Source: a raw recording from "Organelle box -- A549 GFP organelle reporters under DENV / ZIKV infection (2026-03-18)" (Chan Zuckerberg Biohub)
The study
Live A549 human lung adenocarcinoma cells, each well carrying one GFP-tagged organelle marker (six in all), were imaged in 3D every 6 h on a spinning-disk confocal under four conditions: two uninfected replicate wells, Dengue virus and Zika virus. The collection allows organelle and cell appearance to be compared across conditions over time.

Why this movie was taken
It is one of 9 Dengue fields from well C5 with this marker; nobody selected it for what it shows. Left: GFP-tagged ATP1B3, a plasma membrane marker, as a maximum projection that may not span the whole cell depth (gamma 0.7; brightest parts can saturate). Right: label-free phase of the same field, one plane, reconstructed from brightfield. Scale 0.353 µm per pixel. Only 4 frames, at 0, 6, 12 and 18 h after the first frame. Filming began a few hours after virus was added; exact delay and dose are not given. No channel reports which cells are infected. Cells can move, divide or detach unseen between frames. Bleaching, drift and focus are uncorrected. Fields of one well may overlap and are not independent replicates.

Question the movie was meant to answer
In a Dengue-exposed well, do ATP1B3-GFP distribution and brightness, and cell shape, number and position, change over 18 h, and if so, how?

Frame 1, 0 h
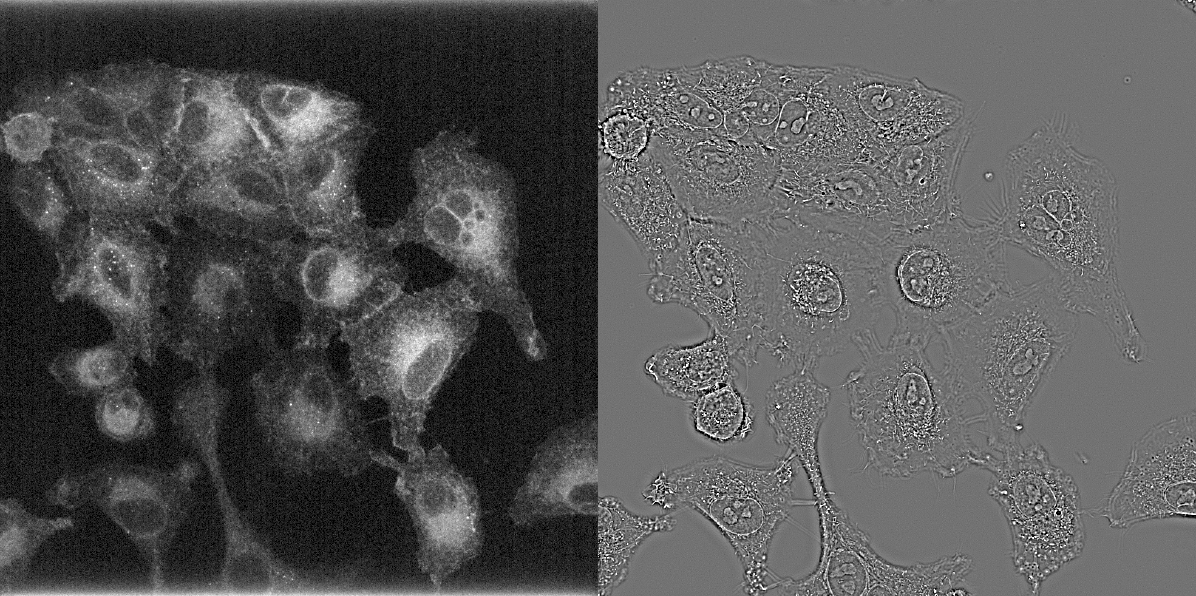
These A549 cells, derived from lung epithelium, carry GFP on ATP1B3, the β3 subunit of the Na,K-ATPase. From other work, β subunits pair with the catalytic α subunit in the ER and let the pump pass through the Golgi to the plasma membrane, where it exports Na⁺ and imports K⁺. Dengue virus builds its replication sites on ER membranes and uses the same secretory route, so the experiment can ask whether infection alters pump traffic, adhesion or survival.

At this first time point, a few hours after virus was added, ATP1B3 marks more than the cell surface. It outlines nuclei and fills a perinuclear haze, so much of the tagged protein probably sits in the ER and nuclear envelope, perhaps as unassembled β subunit. Bright seams between some neighbours show the junctional surface pool, and scattered puncta are probably transport vesicles or endosomes. Brightness varies between cells, probably through unequal expression.

Most cells are spread and adherent, packed into an epithelial island above and looser below, where one cell extends a long, thin process. A few are rounded, whether dividing, poorly attached or dying. One cell holds several unequal nuclei, probably from earlier faulty division. Nothing here identifies infected cells.

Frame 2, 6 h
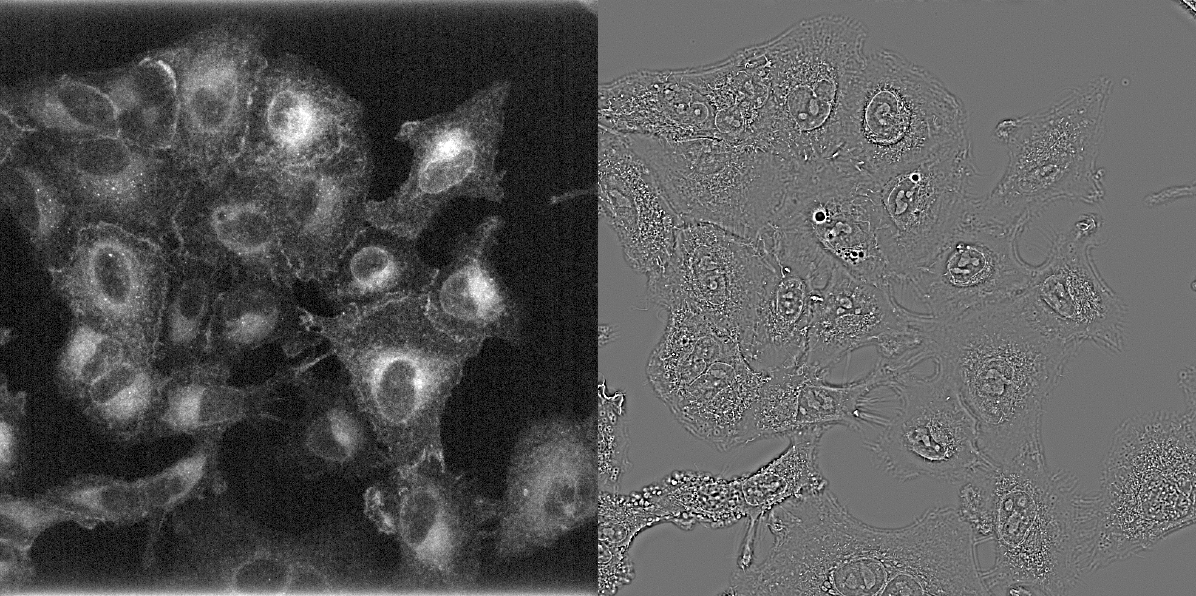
The cells have stayed attached and motile, rearranging the epithelial sheet rather than dying. Its margin has advanced at the top, neighbours have regrouped below, and the rounded cells seen earlier are no longer evident; a spread pair now lies where two of them were, so they probably flattened. The multinucleated cell cannot be found. Two cells with single nuclei occupy its area, but whether it divided, left or was replaced is unseen.

ATP1B3 now traces more cell edges and contacts as thin, irregular seams, while several cells concentrate it in a compact patch beside the nucleus, probably ER and Golgi. Together these fit continued synthesis and delivery to the surface, though focus or changed cell height could also sharpen both. Bright puncta are about as numerous as before.

One island cell has gained round vacuoles, the largest about 3.5 µm across and excluding ATP1B3, and a neighbour holds a single one beside its nucleus. In phase their interiors are optically thinner than the cytoplasm, whereas nucleoli are denser, so they are more probably fluid-filled, such as swollen endosomes, than lipid droplets. A granular, elongated group at lower left looks thicker and may be retracting. Neither change identifies Dengue infection.

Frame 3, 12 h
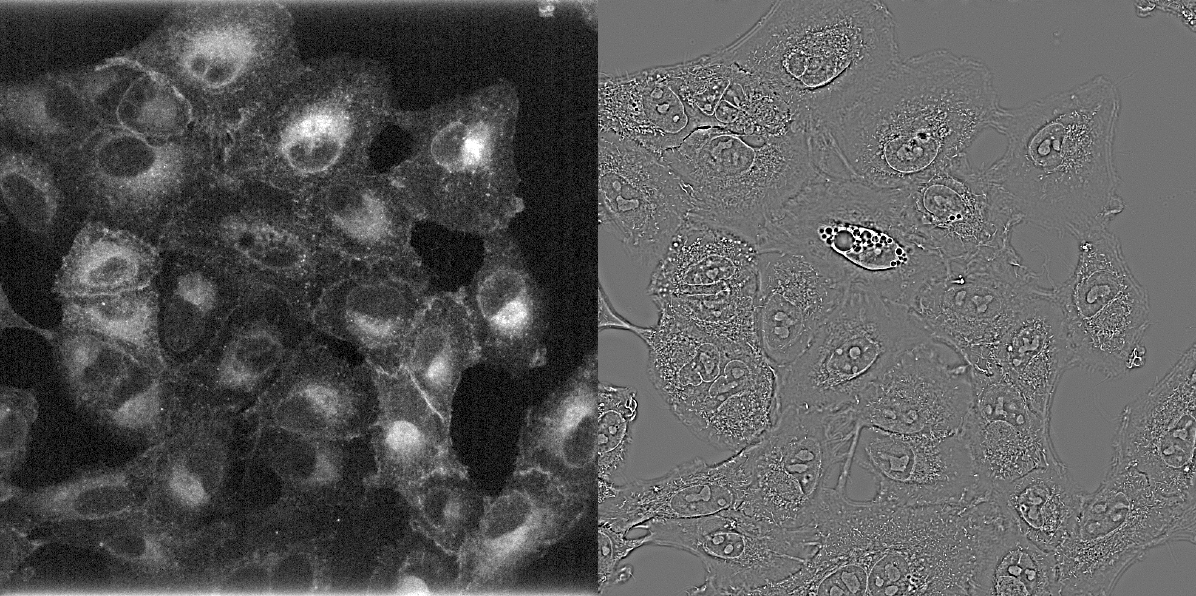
The cells are closing gaps in the epithelial sheet, and the field looks more crowded, so growth or immigration is outpacing any loss. The upper right cell, which had reached the island only by a thin tail, is now broadly joined to it, with a small gap enclosed above the contact and a larger one, about 50 µm² by area, beneath. Where one large ATP1B3-outlined cell lay at the left, two smaller cells now share a seam, probably daughters of an unseen division. Lower down, neighbours share a straight, bright ATP1B3 contact, where two apposed membranes would add their signal. The granular group at lower left has flattened into spread cells, so its suspected retraction did not continue.

Many cells keep ATP1B3 beside the nucleus as well as at edges, so the tagged subunit's distribution shows no sheet-wide shift.

The vacuolated island cell stands out: small vacuoles now crowd around its nucleus beside one of about 7 µm, and they leave holes in the ATP1B3 signal. Two neighbours hold only a few small ones. Their low optical density still favours swollen endosomal or ER compartments over lipid. Viral stress is possible, but without an infection marker it cannot be shown.

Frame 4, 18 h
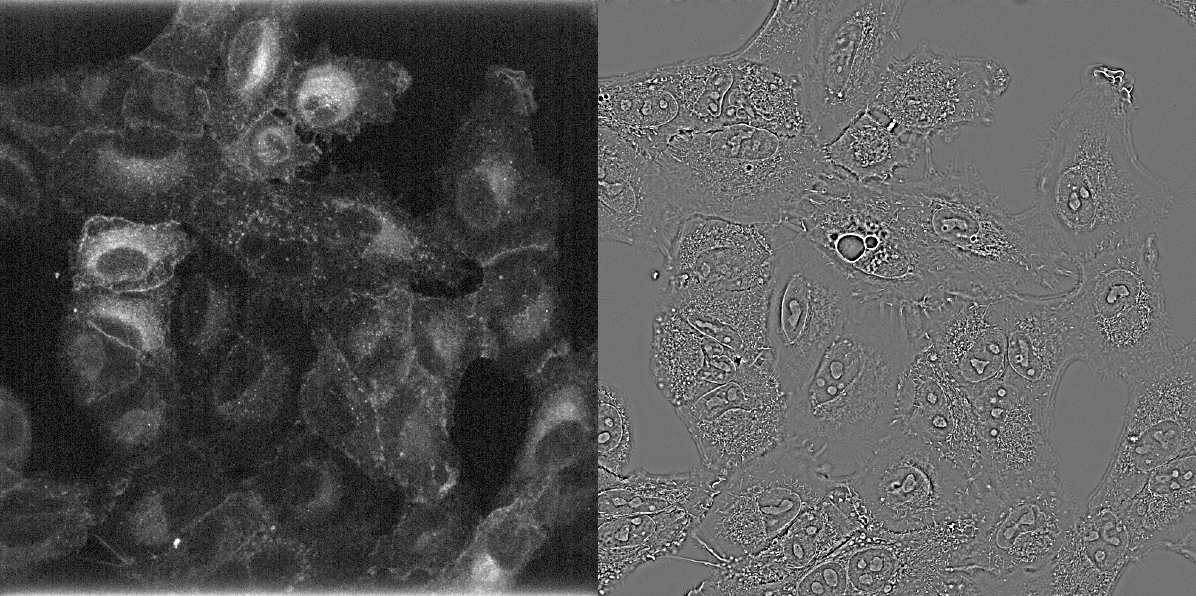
The cells are losing internal ATP1B3 signal while the sheet keeps remodelling. Many perinuclear patches dim, two on the right to about a third, and typical signal across the cells falls by about a fifth, so a simple transfer from inside to the surface is not supported. Thin seams and puncta still stand out, including puncta beside the vacuoles. Bleaching alone is unlikely: other fields of this Dengue well dim too, but uninfected fields filmed on the same schedule do not. Less synthesis, faster turnover or a focus offset in this well remain possible. Two left-hand cells and one at the top hold or gain signal, so the loss is not uniform.

The upper right cell has lost contact with the upper island and stretched out, with a ruffled ATP1B3-rich edge at its far end, while keeping neighbours below. The small gap beside it has opened, and the larger one beneath has narrowed. Along the upper margin, two compact, frilly-edged cells occupy ground where one broad cell lay; retraction, migration or an unseen division could explain this.

In the vacuolated cell, the largest vacuole has grown from about 7 to 9.5 µm while the small ones thin out, which fits fusion or continued swelling. The cell remains spread, so it has not collapsed. The field shows no widespread detachment, and one well without an infection marker cannot assign these changes to Dengue.

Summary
A549 cells build an adherent, motile epithelial sheet. ATP1B3, the Na,K-ATPase β3 subunit, is known from other work to pair with α subunits in the ER before the pump reaches the plasma membrane; unassembled subunits are held in the ER (PMC8192048). At 0 h, the tagged subunit marks nuclear outlines, a perinuclear haze, puncta and some junctional seams, so it probably occupies the secretory pathway as well as the surface. By 6 h the margin has advanced, more edges are traced, and several cells hold compact juxtanuclear patches, probably ER and Golgi. By 12 h the cells have closed gaps and crowded the field through division, immigration or both. By 18 h many patches and the general cell signal are dimmer while thin seams and puncta persist, and one left-hand cell has brightened slightly. Two compact, frilly cells now border an opening at the upper margin, and the upper right cell has stretched away. One island cell gained vacuoles by 6 h, was crowded with them at 12 h, and showed one much larger vacuole at 18 h.

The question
Partly answered. ATP1B3 distribution changes in individual cells: perinuclear patches become prominent at 6 and 12 h, then many dim by 18 h. Typical signal over the cells falls about 22% from 12 to 18 h. Two other fields of the same Dengue well fall by 17 to 27%, whereas three uninfected fields from two wells hold steady or rise by up to 10%, so bleaching on the shared schedule is an unlikely cause. Only one Dengue well was compared, and a focus offset in it could do the same. Surface marker is not lost uniformly. Cells flatten, stretch and rearrange throughout; the area they cover grows from about three quarters to nine tenths, and uninfected fields fill in as well. There is no widespread rounding or detachment, although unseen losses cannot be excluded. The dimming is a candidate effect of infection, not a demonstrated one: infected cells are unmarked, and six-hour gaps break cell tracking.

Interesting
1. The vacuolated cell goes from a few vacuoles (largest about 3.5 µm, 6 h) to many around its nucleus (largest about 7 µm, 12 h), then one of about 9.5 µm with fewer small ones (18 h). Their low optical density in phase favours endosomal or ER swelling and fusion over lipid droplets; viral stress is possible. Small vacuoles also appear in cells of another Dengue field and are rare in the uninfected fields, but the numbers are low. I am confident of the vacuoles, but less sure it is the same cell throughout. Test with lysosomal, ER and lipid dyes, viral NS3 staining and minute-scale imaging, against uninfected wells.

2. Internal ATP1B3 dims in many cells while seams and puncta persist (12 to 18 h). Reduced synthesis or faster turnover, perhaps virus-driven, could explain it; crowding alone is less likely, because uninfected fields crowd without dimming. Confidence in the dimming is good, in its cause low. Test with replicate Dengue wells, full-depth stacks, surface-only labelling, pulse-chase and an infection marker.

3. A cell with several unequal nuclei at 0 h is gone from its place by 6 h, where two cells with single nuclei lie. It may have migrated, died or divided; the nuclei suggest earlier mitotic error. I am sure of the nuclei, not the fate. Test with histone-labelled, faster imaging.

